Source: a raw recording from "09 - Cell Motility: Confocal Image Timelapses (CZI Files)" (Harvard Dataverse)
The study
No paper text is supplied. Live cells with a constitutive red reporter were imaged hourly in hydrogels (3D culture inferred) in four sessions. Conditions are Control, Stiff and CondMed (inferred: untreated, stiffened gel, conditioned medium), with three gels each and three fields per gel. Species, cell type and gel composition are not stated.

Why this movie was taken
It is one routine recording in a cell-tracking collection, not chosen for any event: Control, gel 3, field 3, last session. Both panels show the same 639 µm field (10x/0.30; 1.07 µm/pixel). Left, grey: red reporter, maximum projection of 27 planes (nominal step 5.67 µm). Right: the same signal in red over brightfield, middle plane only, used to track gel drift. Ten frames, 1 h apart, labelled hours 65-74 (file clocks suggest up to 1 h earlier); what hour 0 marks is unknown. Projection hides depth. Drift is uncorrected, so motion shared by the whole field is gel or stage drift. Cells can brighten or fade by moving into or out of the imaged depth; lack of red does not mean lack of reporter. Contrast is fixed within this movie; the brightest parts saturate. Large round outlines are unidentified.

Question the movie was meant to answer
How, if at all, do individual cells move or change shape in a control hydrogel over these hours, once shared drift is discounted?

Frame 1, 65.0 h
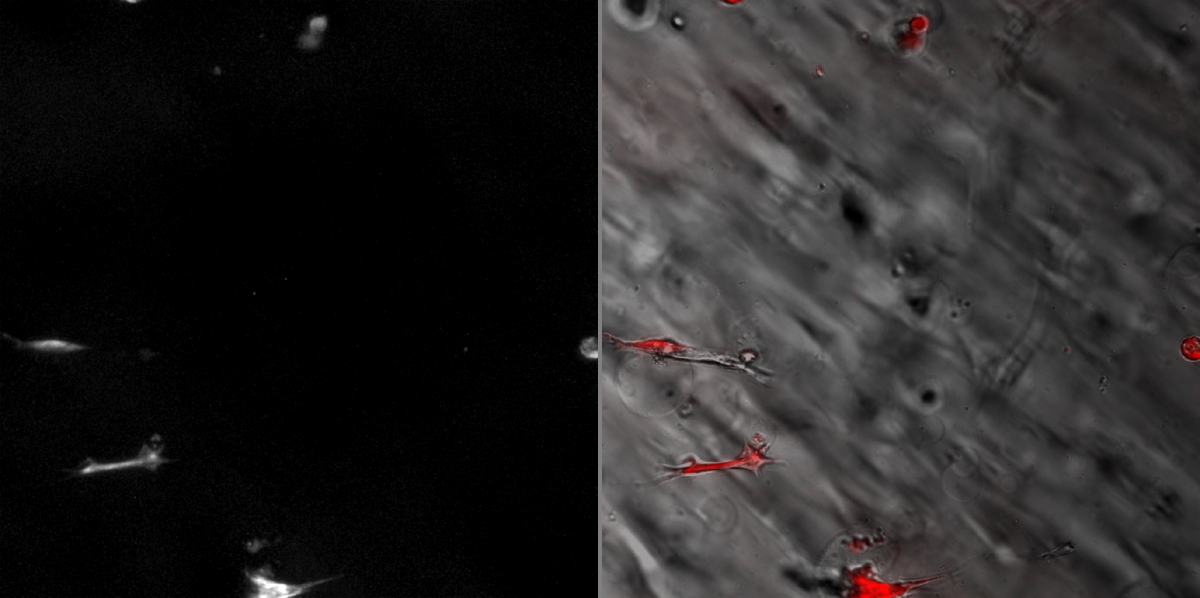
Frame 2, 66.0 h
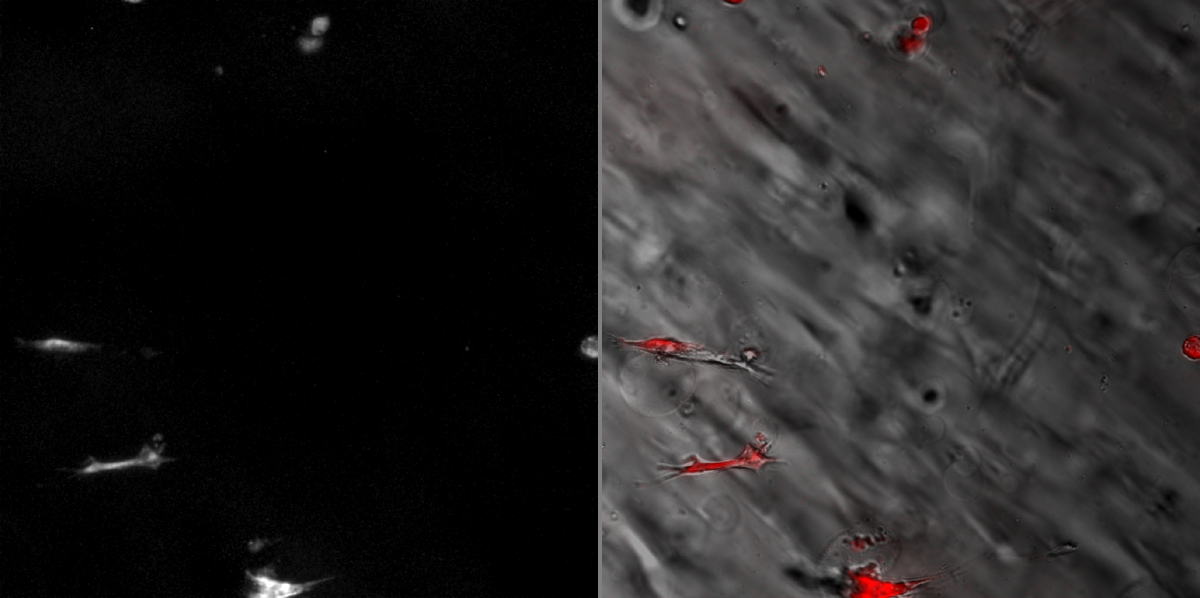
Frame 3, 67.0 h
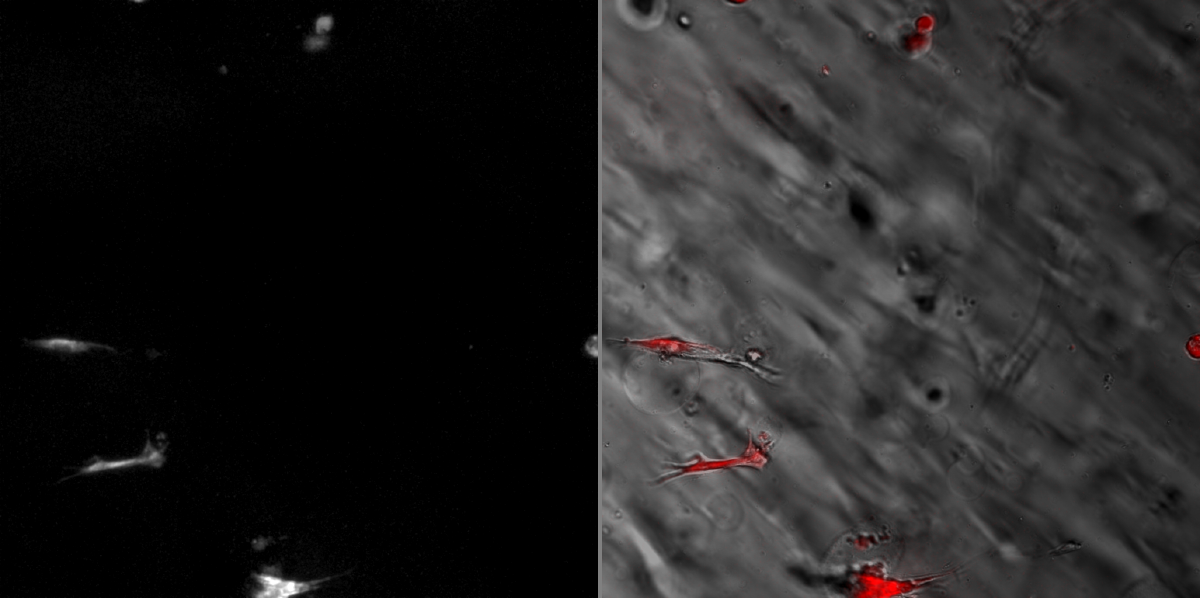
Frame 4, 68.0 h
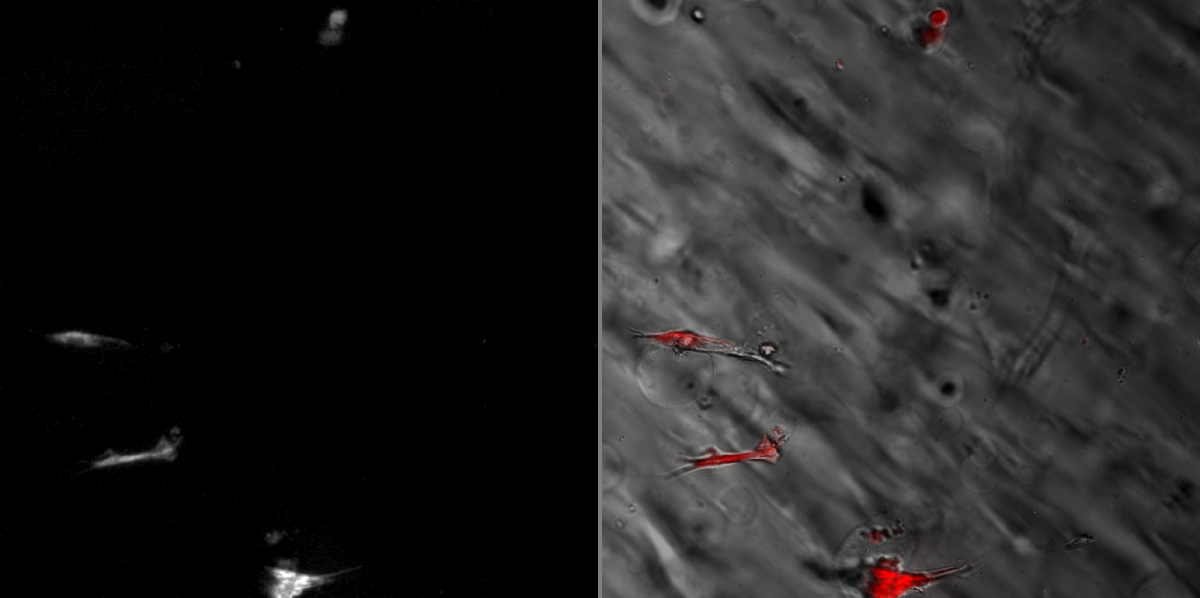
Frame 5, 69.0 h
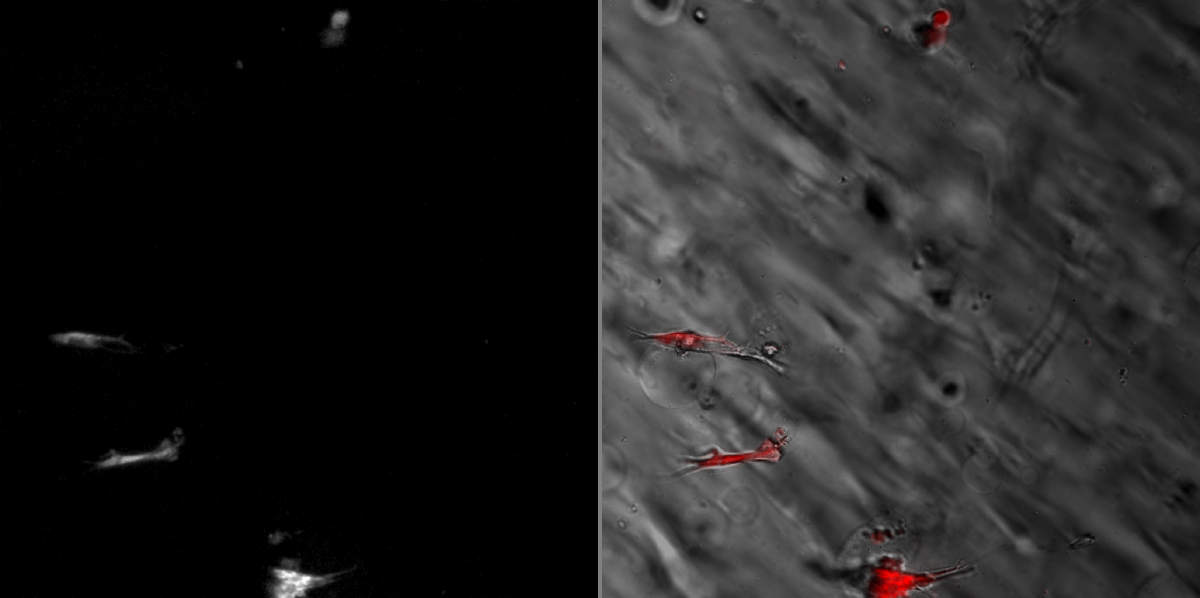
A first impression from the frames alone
A process empties of reporter for hours, keeps its outline, then refills along the same course. Seen: reporter leaves this process between 65 and 70 h while thin prongs or a thread remain in brightfield. A trace returns at 72 h, and the process is filled at 73 h and thicker at 74 h, while the cell body stays in place after drift is discounted. The late gain was judged larger than the shared brightening. Established: cells can retract to thin tethers or retraction fibres and later reuse them. Inference: a retained thin process may store the cell's earlier shape, letting it reoccupy a direction by cytoplasmic flow instead of new outgrowth. Tilting out of the imaged depth, or clipping of the first tip by the field edge, could mimic part of this.

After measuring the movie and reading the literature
Cell arm thins to threads, then refills
One elongated cell in a gel drew its contents out of one arm over about five hours, leaving fine threads, and then thickened an arm again along almost the same line; this was seen once, and whether the threads guided it is untested.

This is one process of one cell, in 1 of 6 movies. The test that would settle cause, a membrane label or raw stack at short intervals, cannot be run here, and one part of the first description came out against it: the outline is not kept throughout.

A spindle-shaped cell in an untreated gel has a process pointing left. After drift correction the body stays within about 2.5 px. At 65 h the process is beaded and filled, with several prongs. A bead-like end moves towards the body by 67 h, and by 70 h no reporter is detected along the outer course. A faint trace returns at 72 h; the arm is clearly filled at 73 h and thicker at 74 h, reaching about half its first share of body signal.

The main danger is a brightness dip shared by all 6 movies, with background clipped to black. In Control Gel2 Image1 the dip dims a tip whose brightfield barely changes. It exaggerates the emptying here, so 'empty' means below detection. It is not the whole cause. At 65 and 71 h the body is equally bright, yet process signal drops from 20.8 to 0.7; at 72 and 74 h the body again matches, yet the distal half goes from nothing to 8.2. Maximum projection hides depth but should not hide an arm inside the stack; leaving the stack is unlikely because cell and threads are sharp in the middle plane.

Brightfield gives an independent check. Contrast along the final course exceeds nearly all of 170 background placements in every frame from 68 to 74 h, at least four hours of thread before the arm is clearly filled, and rises to 27 at 74 h. At 67 h it is not clearly above background: a straight thread lies 5-6 um away, and two prongs appear at 68 h. So one thread lasting from first to last is not shown, although first and last courses agree within about 2 um.

The far part is thicker than the neck at 73-74 h, but the first trace at 72 h is nearer the body, so the direction of filling is undecided.

Best reading: retraction to residual prongs, then thickening along one of them. Main rival: a new prong on the same matrix track. In Control Gel2 Image3 an arm re-extends along its own line with no visible thread, so reuse of a direction need not require one. Stored shape and flow remain untested.

The record does not discuss this and no paper was found. Regrowth along retraction fibres is already named for neurites (PMC3705140), and fibres as shape memory for dividing cells (PMC7614879). What is left is one slow example in a hydrogel.

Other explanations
1. Near-complete retraction, then a new prong at 68 h along the same matrix track or adhesion line, thickened later: about 22%. For: no clear thread on the course at 67 h, rearranged prongs at 68 h, thread-free re-extension in Control Gel2 Image3. Against: remaining prongs at 66-67 h show the retraction was not complete. Needs a membrane label; not runnable here.

2. Shared brightness dip with black clipping as the whole cause: about 3%. For: dip in 6 of 6 movies; it can hide a tip. Against: matched frames 65/71 h and 72/74 h and brightfield thickening.

3. Movement out of the imaged depth: about 5%. For: effective depth is uncertain and raw stacks were not available. Against: a maximum projection of 27 planes (nominally about 150 um), with cell and threads sharp in the middle plane. A focus change could explain part of the 67 h brightfield appearance.

4. Field-edge clipping: hides only the outermost tip at 65 h (aligned x < 23); the measured region x 26-55 is always in view.

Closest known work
Nearest: PMC3705140 (opened at passages), growth-cone collapse in NG108-15 cells. Its introduction lists 're-growth along neurite remnants (retraction fibers)' as a known fate, and it describes retraction-bulb and retraction-fibre forms. Same: bulb, lasting fibres, regrowth along the remnant. Differs: neuronal cells, minutes, no hydrogel; the regrowth line is background rather than its own measurement. Left as new: only an instance over hours in a hydrogel cell of unstated type.

PMC7614879 (opened at passages): retraction fibres as a memory of interphase shape that guides daughter-cell respreading. Same: fibres storing shape. Differs: mitotic rounding; here one process of a cell that stays elongated. It already covers the first reader's 'stored shape' idea.

PMC4167701 (opened at passages): lamellipodia cycling around adherent filopodia; about 30 s and 1 um, flat substrates.

PMC5893312 (opened at passages): branched dynamic protrusions in 3D collagen; passages returned say nothing on reuse.

PMC7374753 (opened): passages returned only a reference list; abstract describes twines whose secondary extensions fill in.

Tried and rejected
Shared dimming as the full cause: rejected by matched frames and by passing the late process through the measured dimming. Outline kept throughout: rejected at 67 h. Distal-first refill, stated in my first draft: withdrawn, because the 72 h trace is proximal. Single-column brightfield depth as proof of a thread: withdrawn for 66 and 69-71 h because it lies within its null; replaced by course-averaged contrast with 170 null placements. High-low-high detector counts: not used, since they also pick up dip-driven rims and saturated clumps.

